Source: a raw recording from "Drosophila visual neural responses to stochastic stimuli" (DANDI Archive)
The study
The authors alter ion channel expression in single cell types of the fly motion-detection circuit, to ask how the timing of excitatory and inhibitory inputs relates to the speed tuning of direction-selective T4 (light edges) and T5 (dark edges) cells. T4 receives excitation from Mi1 and Tm3 and inhibition from Mi4 and CT1.

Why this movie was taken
It is one of many recordings from different flies and genotypes, including controls, and was not chosen for what it shows. This living female has RNAi against the potassium channel slowpoke in Tm3. T4 and T5 in the optic lobe carry GCaMP6f (brighter when calcium rises), imaged by two-photon. Left: fluorescence, fixed contrast. Right: dF/F against each pixel's 25th percentile in this clip, black -46.0% to white +252.1%, dim pixels damped. The session used visual stimuli, but what was shown, and when, is not stored. The clip covers 0 to 59.69 s (195 frames, 4 raw frames averaged each, assuming 13 Hz), the start of a longer recording. Stored frames appear motion-corrected, so black margins or jumps may occur; horizontal stripes or uniform background flicker are probably stray stimulus light. Scale is not recorded; orientation may be rotated or mirrored.

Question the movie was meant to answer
Does calcium in T4 and T5 change during the session in this genotype, and if so when and where?

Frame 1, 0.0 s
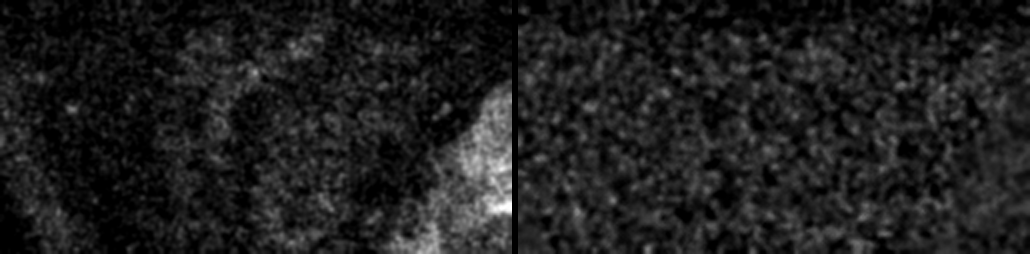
T4 and T5 neurons are at rest or only weakly active here, with calcium near the low end of its range for this clip. GCaMP6f outlines faint, curved bands of neuropil, and the dF/F map shows only scattered grain, with no patch or layer standing out. The much brighter wedge at one edge is also flat in dF/F, so its brightness probably reflects dense indicator, cell bodies or autofluorescence rather than a calcium response.

In work on other flies, T4 dendrites in the medulla compare excitation from Mi1 and Tm3 with inhibition from Mi4 and CT1, arriving from neighbouring points in visual space. T5 does the equivalent for dark edges in the lobula. Both send axons to the lobula plate, where four layers each carry one direction of motion. The dim bands may be part of this neuropil, but the frame cannot assign layers or separate T4 from T5.

Slowpoke is a calcium-activated potassium channel that helps repolarize cells. Its knockdown in Tm3 could prolong or reshape Tm3's output and so shift the timing of excitation onto T4, while T5, fed mainly by other cells, should be less directly affected. Calcium in T4 and T5 reports the outcome of this integration, but without a control this clip cannot isolate the knockdown's effect.

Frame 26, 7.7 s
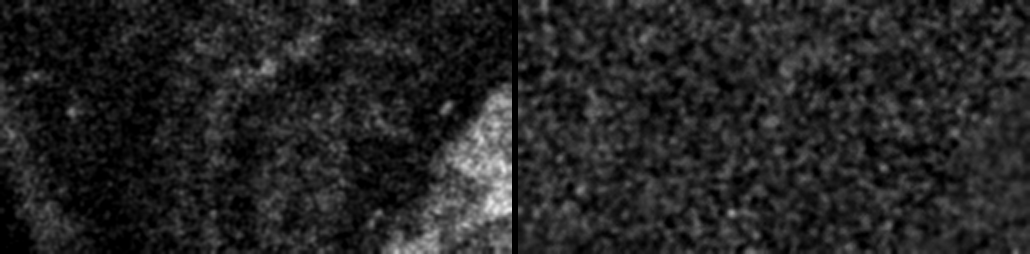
T4 and T5 stay quiet through these first eight seconds: no layer or patch of neuropil raises its calcium and holds it. The curved bands keep their faint GCaMP6f signal, while the dF/F map remains grain that rearranges from moment to moment. Small specks brighten and vanish without recruiting their surroundings, so they do not count as responses. The bright wedge also stays flat, which supports the earlier reading that its brightness is not activity.

In other flies, T4 and T5 respond weakly to static scenes and strongly to moving edges, because their threshold passes little until excitation arrives in the right order. Quiet here probably means that no effective motion is driving these cells, though the stimulus timing is unknown. Losing slowpoke in Tm3 evidently does not set off obvious bursts in the imaged arbors at this stage. A steady shift in baseline would be invisible, since dF/F is measured against each pixel's own low level.

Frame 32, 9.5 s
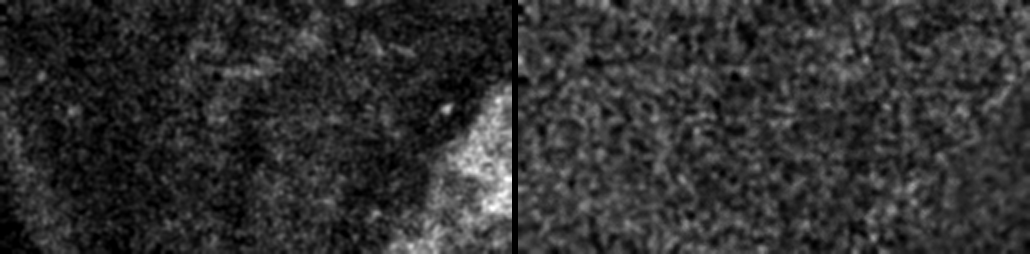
T4 and T5 still show no calcium response while the scene in front of the fly probably begins to brighten. No band of neuropil rises above its neighbours, yet from about 8 s a diffuse light builds up, lifting the dark gaps as much as the labelled arbors; the gaps are already roughly a third brighter by 9.5 s. Calcium entering T4 or T5 should follow the arbors, so this lift is most likely light from the visual display reaching the detector, and dim tissue shows it most strongly in dF/F.

If so, it is the first clue to the stimulus: the display stays dark for about eight seconds and then brightens gradually. A light edge entering the display would do this, and T4 cells in the imaged columns should stay silent until the edge reaches the part of the eye they view. A uniform brightening is also possible, and a brief, weak response within the bands cannot be excluded at this signal level.

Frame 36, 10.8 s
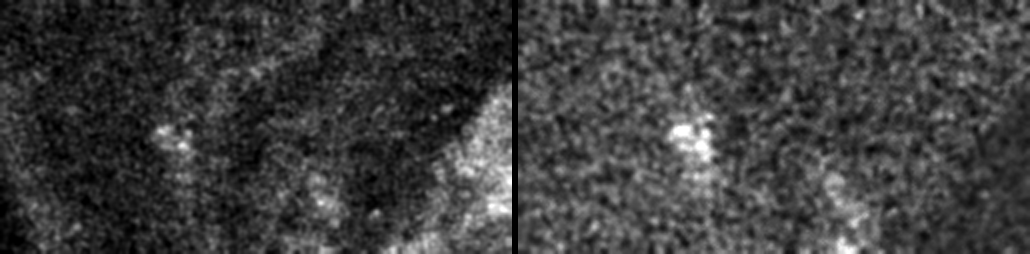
Calcium now rises sharply in T4 and/or T5 arbors, the first clear response of the clip. A faint haze appears in the outer strip of the band farther from the wedge at 10.2 s and strengthens at 10.5 s, when a spot at the field's edge also lights up in the nearer band. By 10.8 s a clump in the first band is near the top of the dF/F range and an elongated patch stands in the second. Both are also new in raw GCaMP6f fluorescence and confined to the bands, so neither displacement nor stray light explains them.

The clump at 10.8 s lies farther along its band than the haze that preceded it, so activity is already travelling. The diffuse display light is still rising, about halfway to doubling or more, which suggests that a light edge is crossing the eye and recruiting neighbouring columns in turn. That makes T4 the likelier cell type here, although the edge itself is not seen. Activity in two separate bands could reflect two lobula plate layers, or dendrites and axon terminals. At least some of these cells can respond strongly after slowpoke knockdown in Tm3.

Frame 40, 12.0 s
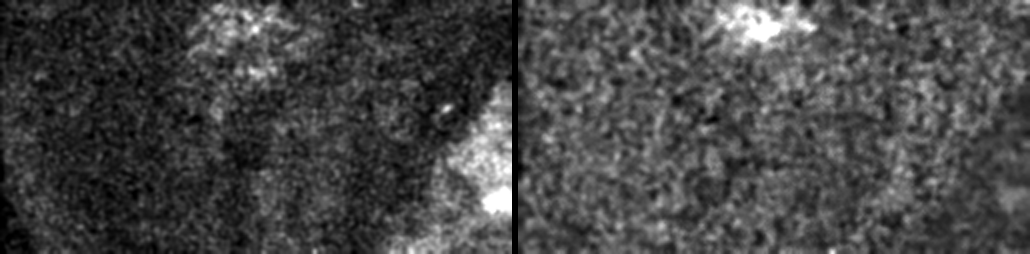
T4 and/or T5 neurons now respond in sequence along the neuropil: calcium rises in one set of arbors, then in arbors farther along the same band. The strong dF/F patch spreads into a weaker, longer haze at 11.1 s, reappears compactly farther on at 11.4 s, then advances to the field's edge by 12.0 s. The neighbouring band's weaker patch advances the same way until 11.4 s, then fades to near the grain.

Each site stays active for only about 0.3 to 0.6 s, fitting brief drive and fast GCaMP6f decay. The arbors map visual space, and the display light keeps rising throughout, so a light edge sweeping across the eye probably recruits neighbouring columns in turn. T4 cells respond to such brightness increments and T5 to decrements (PMC5582866), so this is probably mainly a T4 wave. A uniform brightening would not produce travel, and a self-generated wave is unlikely. Tm3 knockdown has not made calcium linger for seconds at any site.

The wedge brightens a little as a whole with the display light, but one spot in it rises more than its surroundings by 12.0 s; this may be local activity, though nothing identifies the cell.

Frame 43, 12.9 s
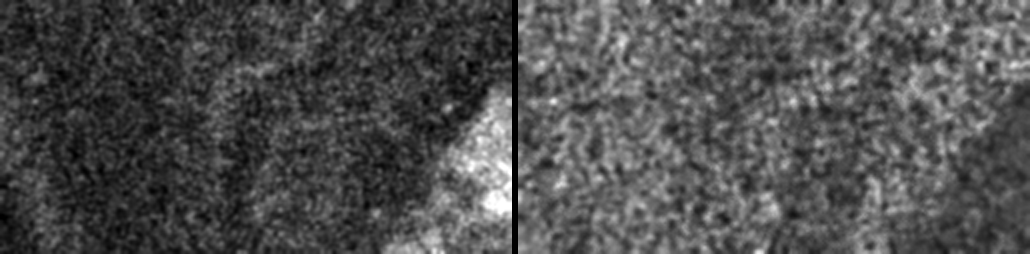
The calcium wave in T4 and/or T5 runs out of this field, and the arbors left behind return to rest. At 12.0 s a broad group near the field's edge is strongly active; by 12.3 s a smaller group is active farther along in the same direction of travel, and at 12.6 s only a faint remnant stands right at the edge before dF/F returns to the grain. The active site keeps advancing until it reaches the border while the display light is still rising, so the drive has probably moved on to columns outside the view rather than stopped.

No site fires again through 12.9 s, so each set of arbors was active only briefly. Calcium clears within about 0.6 s, as expected when input stops and GCaMP6f decays, so slowpoke knockdown in Tm3 leaves no visible after-response lasting seconds. Smaller timing changes would be hidden by the 0.3 s averaging.

The spot in the wedge peaks at 12.3 s and then dims as the wave leaves, which fits brief local activity, although a change of focal plane cannot be excluded.

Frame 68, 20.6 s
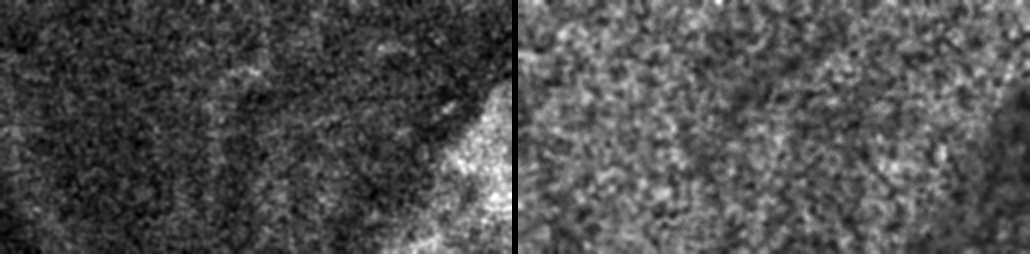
T4 and T5 fall silent although the scene probably stays bright: through 20.6 s no set of arbors shows a calcium rise resembling the wave. The diffuse display light stops climbing at about 14 s and holds a plateau until about 20 s, which is why the dF/F map looks lighter in gaps and bands alike. A faint dF/F streak along the inner curved band at 15.4 s is gone by 16.6 s and barely exceeds the grain, so it is at most a weak response.

This fits what is known of T4 and T5 in other flies: they respond to edges moving across their receptive fields and little to steady brightness. The wave therefore looks tied to the brightening itself, probably a light edge that has now left the display, rather than to the start of ongoing activity. No rebound or repeat follows, which gives no sign that losing slowpoke in Tm3 leaves this circuit persistently excitable, though a matched control would be needed to show that.

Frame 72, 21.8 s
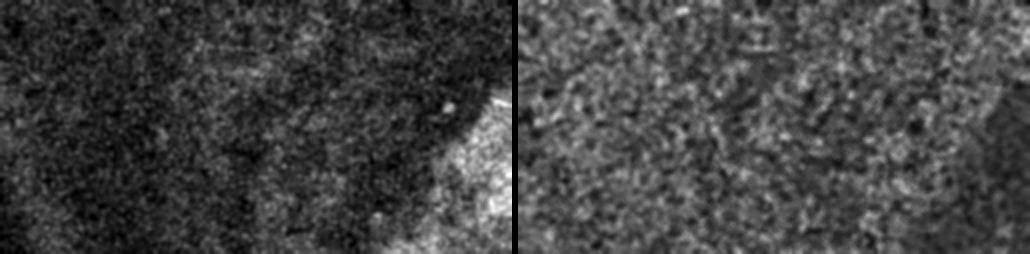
T4 and T5 neurons stay at rest from 20.6 to 21.8 s as the scene probably begins to darken: no set of arbors raises its calcium and holds it, or passes a rise to its neighbours. Two pinpoint spots in the inner band at 21.2 s, and a small dF/F spot beside the wedge at 20.9 s, each appear in one averaged frame and recruit nothing around them, unlike the broad patches that advanced at 10.8 to 12.0 s.

The diffuse display light starts to fall at about 20.5 s, in the gaps as well as the bands, so the darker dF/F grain is not inhibition lowering calcium; GCaMP6f would in any case report inhibition poorly in cells already near baseline. A dark edge entering the display would cause this fall and should drive T5 rather than T4 once it reaches the imaged columns.

Continued quiet fits cells that the edge has not yet reached. It adds no evidence that slowpoke knockdown in Tm3 makes T4 spontaneously active, but weak responses could be lost in this noise.

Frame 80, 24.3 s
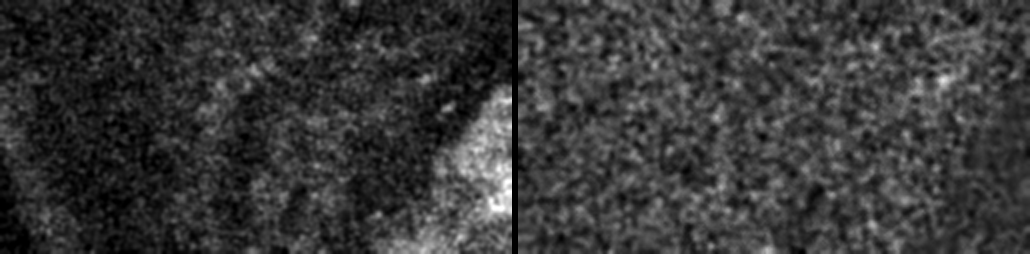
T4 and/or T5 neurons respond again in two neighbouring bands of neuropil, this time while the display light is falling. The arbors are quiet at 22.2 s, but by 22.8 s one compact calcium patch stands in each band, both also bright in raw GCaMP6f. At 23.1 s the patch nearer the wedge is weaker and lies slightly farther along its band, and at 23.4 s a fainter haze lies well along the other band. The travelling part is over by 24.0 s, though a faint rise remains at the inner band's bend.

The wave runs in the same direction as the first and mainly along the same strips, but is weaker and recruits fewer arbors. A dark edge following the light edge across the eye in the same direction would do this, so T5 cells are probably the main responders. T4 and T5 with the same preferred direction send their axons to the same lobula plate layer (PMC5582866), which would explain why light and dark edges activate the same strips.

The coupling to a change in display light makes spontaneous activity unlikely. The small spot near the wedge at 24.3 s could be weak new activity or noise.

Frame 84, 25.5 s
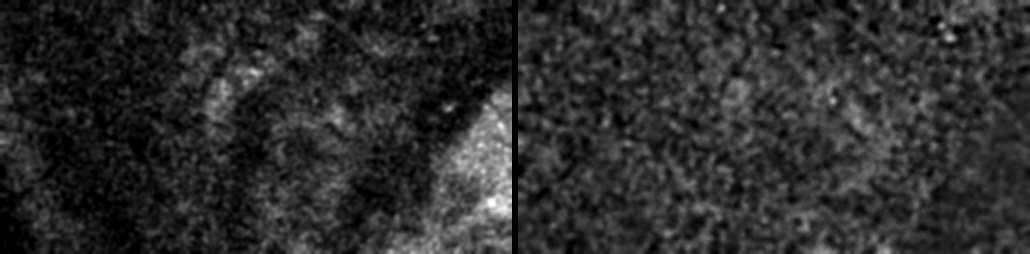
T4 and/or T5 arbors begin a weak, slow response after the second wave instead of returning fully to rest. At 24.3 s calcium is low, and the small spot near the wedge is gone by 24.6 s with no recruitment around it. From 24.6 to 24.9 s, however, the bend of the inner curved band and parts of the nearer band rise slightly but consistently above their resting level, and they keep rising to 25.5 s, when a faint, broad dF/F haze covers the same places. The brightening is confined to these arbors and the tissue does not shift, so calcium is a likelier cause than drift.

The rise stays at its sites rather than travelling, and it builds over about a second while the display light is in the last part of its fall. The drive could be the trailing part of the darkening acting on T5, or a slower input that follows it. It is not a simple tail of the second wave, because it grows after that wave has passed. Nothing here ties it to slowpoke loss in Tm3.

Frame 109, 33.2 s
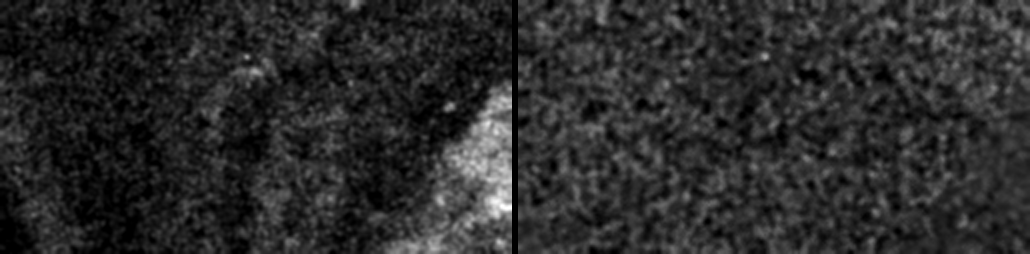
T4 and/or T5 neurons carry a slow, stationary response in both bands as the scene finishes darkening. The weak rise seen by 25.5 s strengthens at the same sites, peaks at 26.5 s with clumps at the inner band's bend and a broader patch across the nearer band, and fades to rest by 28.0 s. Raw GCaMP6f shows it as clearly as dF/F. Sites stay above half their peak for about 0.9 to 1.5 s, two to three times as long as in the travelling waves.

Several groups of arbors are active together and the main sites do not advance, so this is probably not one narrow edge passing from column to column. The response includes strips that the second wave largely left silent, so cells with different preferred directions may be driven together. It ends as the display light reaches its floor, which suggests a link to the last stage of darkening, probably in T5, though the stimulus itself is not seen.

From 28.0 to 33.2 s the display light stays low until it starts to rise at about 32.5 s, and no site responds, so the cells are quiet in steady darkness.

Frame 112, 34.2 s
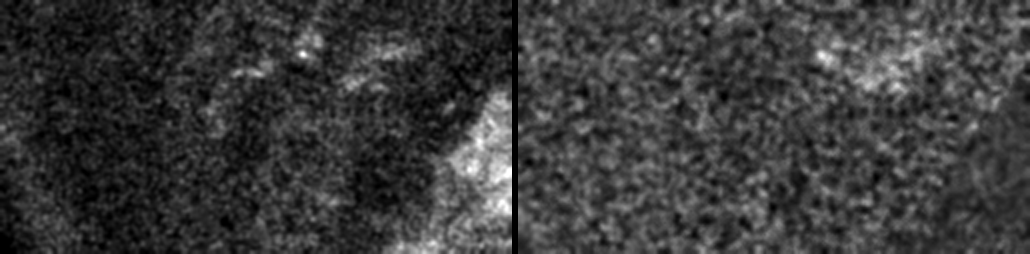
T4 and/or T5 neurons respond again in both bands, now as the display light rises for the second time. Their arbors are near rest at 33.2 and 33.5 s. At 33.8 s a weak calcium haze appears in the outer part of the band nearer the wedge, and by 34.2 s that band holds a broad, elongated rise reaching farther along it, while a compact clump lights up in the inner band. Both are bright in raw GCaMP6f and confined to the arbors, so neither stray light nor movement produces them.

The response starts about a second and a half after the light begins to climb, and its first sites lie at the end of the bands toward which the first two waves travelled. A light edge now entering from the opposite side of the visual field would recruit columns in this order, mainly through T4. One weak haze is still thin evidence for direction. Paired activity could reflect two lobula plate layers, or dendrites and terminals of the same cells. Tm3 knockdown has not stopped these cells from responding to repeated drive.

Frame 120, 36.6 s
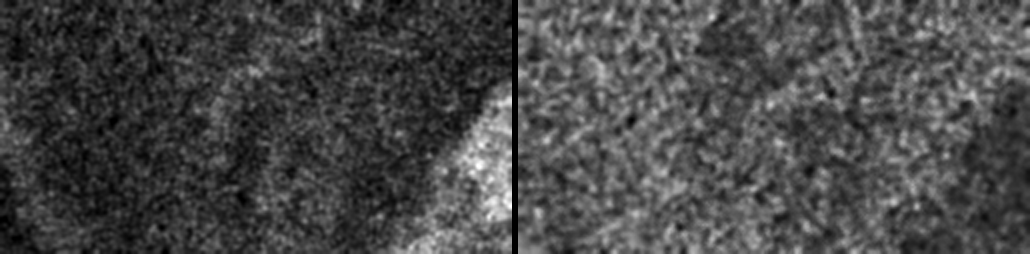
T4 and/or T5 neurons carry this response along both bands in step, in the direction opposite to the first two waves. At 34.5 s a strong clump stands in each band; the inner band peaks at 34.8 s and its activity rounds the bend at 35.1 s, compact groups lie farther along both at 35.4 s, and a weak remnant at 35.7 to 36.3 s leaves at the far edge of the field. Strongly active sites dim within about 0.3 to 0.6 s.

Where their paths can be compared, this wave uses different strips from the earlier ones: the two that face each other in the middle, while the first two waves used mainly the strips on either side. Four parallel strips that divide by direction of travel are what the lobula plate's four layers should look like, since each collects T4 and T5 axons with one preferred direction (PMC5582866). Two strips active together suggest motion with components along two cardinal directions. Which layer is which cannot be read from the frames.

The display light rises throughout, so a light edge driving T4 is the likely cause. The dF/F lift across the field at 36.6 s is that same light, not calcium.

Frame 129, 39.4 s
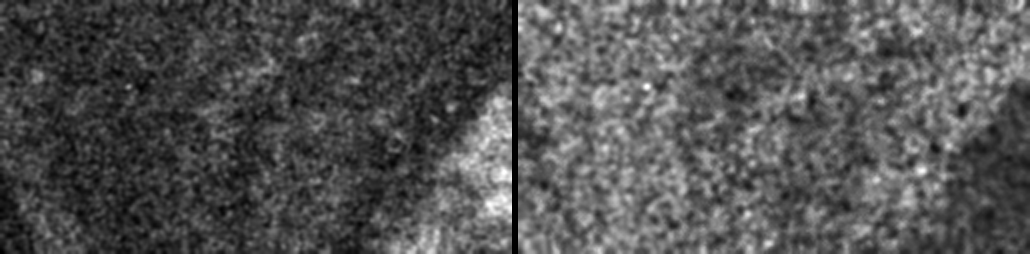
T4 and T5 neurons stay at rest after the wave although the display light climbs to its plateau by about 38 s: through 39.4 s no set of arbors in either band shows a strong calcium rise or passes one to its neighbours. A small raw GCaMP6f spot in the inner band at 37.5 s has no clear dF/F patch around it and is gone by 38.2 s, and the pinpoint dF/F spots at 38.5 and 39.4 s also recruit nothing around them.

The dF/F map again looks lighter in gaps and bands alike, and most of all in the dim tissue beside the wedge, as added light should make it; calcium would follow the arbors.

Quiet under steady light after a strong paired wave repeats what followed the first one. It fits cells that respond while an edge crosses their receptive fields and not to brightness itself, and it gives no sign that losing slowpoke in Tm3 keeps T4 active between episodes.

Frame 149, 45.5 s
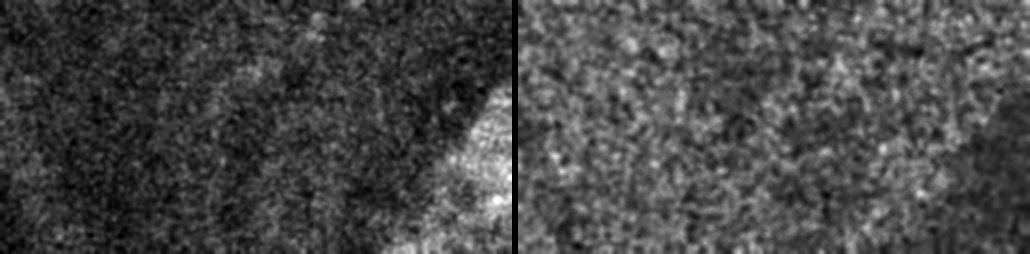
T4 and T5 neurons remain at rest from 39.4 to 45.5 s, first under steady bright light and then as the scene begins to darken: no group of arbors in either band shows a strong calcium rise at any moment. The inner curved band is visible in raw GCaMP6f, most clearly from 41.5 to 44.6 s, but its dF/F hardly leaves the grain, so this is probably resting indicator.

A faint dF/F lift beside the wedge, patchiest at 44.6 s, and a spot at its border at 43.4 s do not travel. The dim tissue there gains proportionally most from the display light, which explains the lift better than activity, though weak drive is possible.

The display light holds its plateau until about 43.5 s and falls after it, as it did before the second wave. The nine seconds of quiet since the last wave therefore match the time the display stays steadily bright plus the time a dark edge would need to reach the imaged columns. Tm3 knockdown still shows no sign of causing sustained activity in these cells.

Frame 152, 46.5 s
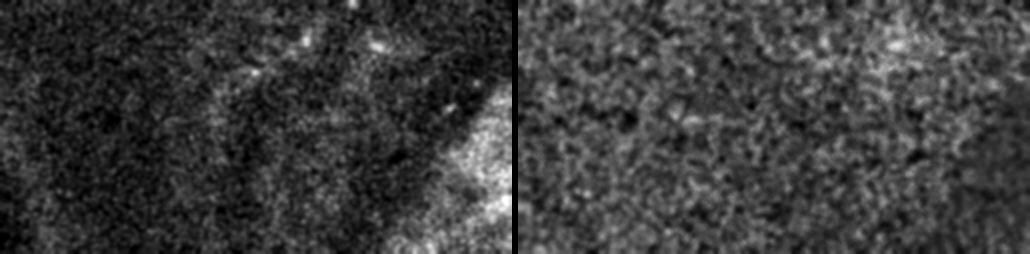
T4 and/or T5 arbors begin a new response as the display light falls, starting in the band nearer the wedge. The band is near rest at 45.5 and 45.8 s. At 46.2 s a thin dF/F streak appears there together with brighter raw GCaMP6f, and by 46.5 s a compact spot with a faint halo lies beside it, slightly farther along the band. The inner band gains small bright points at 46.5 s that also exceed its resting level, so both bands are being recruited. The rise is much weaker than the strongest waves.

The starting sites match those of the wave that began at 33.8 s, and the first shift of site points the same way, although two averaged frames cannot establish a direction. Since the light is now about halfway through its fall, a dark edge entering from the same side as that light edge, driving mainly T5, is the likely cause. Calcium shows no broad or prolonged rise, so the frames add no evidence that Tm3 knockdown makes T4 overactive.

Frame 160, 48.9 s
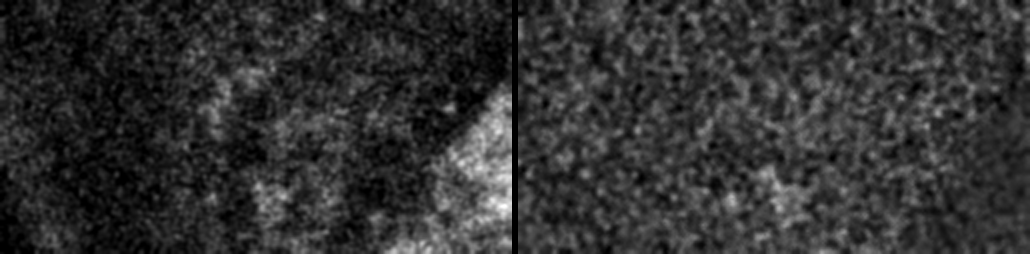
T4 and/or T5 neurons carry another calcium wave through both bands, in the same direction as the wave at 33.8 to 36.3 s. At 46.8 s a faint dF/F arc reaches the inner band. At 47.1 s clumps stand in both bands, and by 47.4 s a strong clump fills the inner band's bend with a weaker patch in the neighbouring band. Both fade by 47.7 s as new arbors farther along light up, and small spots lie farther still at 48.0 s. Raw GCaMP6f follows the main patches, so successive columns are probably driven by a moving edge.

The wave follows the same middle strips as the preceding one, yet the display light is now falling instead of rising. A dark edge moving the same way as that light edge would do this: T5 would replace T4 as the main responder, while the axons of both end in the same direction-specific layers. It is also weaker than that wave, as the earlier falling-light wave was weaker than the first.

Calcium is low at 48.3 s. From 48.6 to 48.9 s a weak patch grows where the wave has passed, which is renewed activity and not simply a calcium tail from Tm3 knockdown.

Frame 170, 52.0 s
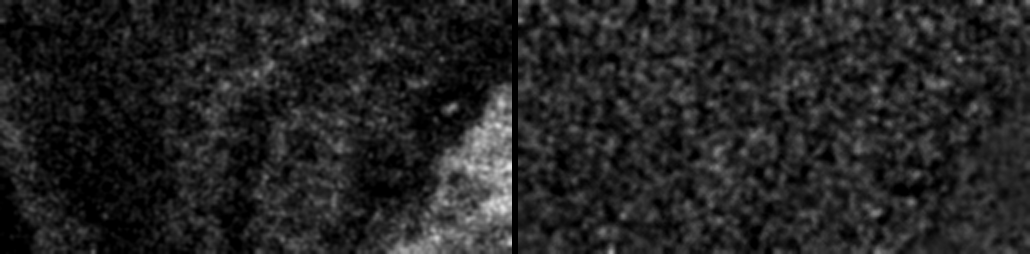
T4 and/or T5 arbors show a weak calcium rise in both bands that lasts two to three seconds, unlike the brief travelling waves. The patch seen at 48.9 s strengthens to a peak near 49.5 s, while a fainter dF/F haze covers more of the band nearer the wedge and part of the inner band through 50.5 s. These sites stay put, weaken by 51.1 to 51.4 s and are at the grain by 52.0 s. Sites remain above half their peak for about 1.2 to 2.2 s.

The event repeats the slow response at 24.6 to 27.7 s. Both follow a falling-light wave, grow in place, spread over several strips and end as the display light reaches its floor; neither rising-light wave has such a sequel. They are therefore probably tied to the last stage of darkening, perhaps through T5, and not random. The places differ: the earlier event was strongest around the bend, this one farther along the nearer band.

The tissue does not shift during the rise, so movement is an unlikely cause, although a change of focal plane cannot be fully excluded. Without a matched control, the long duration cannot be attributed to slowpoke loss in Tm3.

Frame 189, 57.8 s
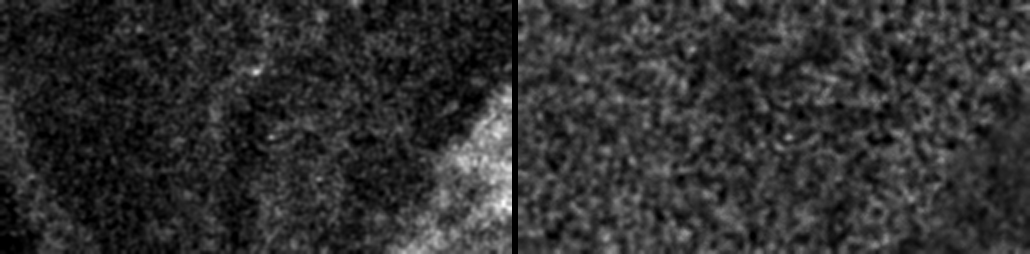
T4 and T5 neurons return to rest after the long, weak response and stay quiet in the dark: from 52.0 to 57.8 s no group of arbors in either band shows a strong calcium rise or passes one along. The inner band's bend holds a small bright GCaMP6f spot at 53.8, 56.0 and 57.8 s, but dF/F there stays within the grain, so at these moments it is probably resting indicator in a dense arbor.

The display light stays at its floor until about 56.5 s and then begins to climb, so by 57.8 s dF/F is lighter across bands and gaps alike. That lifts dim tissue proportionally more than the bright wedge, whereas calcium in T4 or T5 would follow the arbors. It marks the start of a third brightening, about 24 s after the second, and no arbor answers it yet, as expected if a light edge still has to travel to the imaged columns. Tm3 knockdown still produces no evident sustained firing between responses.

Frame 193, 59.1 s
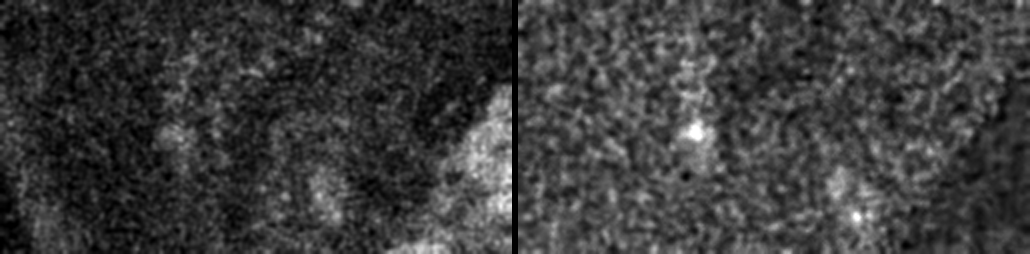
T4 and/or T5 neurons start a new response in both bands about two seconds into the third brightening. The arbors are near rest at 58.2 s, and at 58.5 s a faint lift appears at the field's edge. By 58.8 s a calcium patch stands in the band farther from the wedge, with weaker haze in the nearer one. At 59.1 s the first becomes a strong clump with a faint tail along its band, and the second gains a compact bright spot. Raw GCaMP6f brightens at both sites, so neither stray light nor a shift explains this.

The sites are almost the same as those active at 10.8 s, and the tail points the way the first wave went. The cells thus replay the opening response, probably because a light edge again crosses in the first direction and drives T4 terminals in the same layers. Each travelling wave has come during a rise or fall of the display light, which makes a repeating stimulus much likelier than an internal rhythm. The simultaneous onset again suggests shared drive to both bands. Tm3 knockdown leaves these cells responsive to the end, but its effect on timing needs controls.

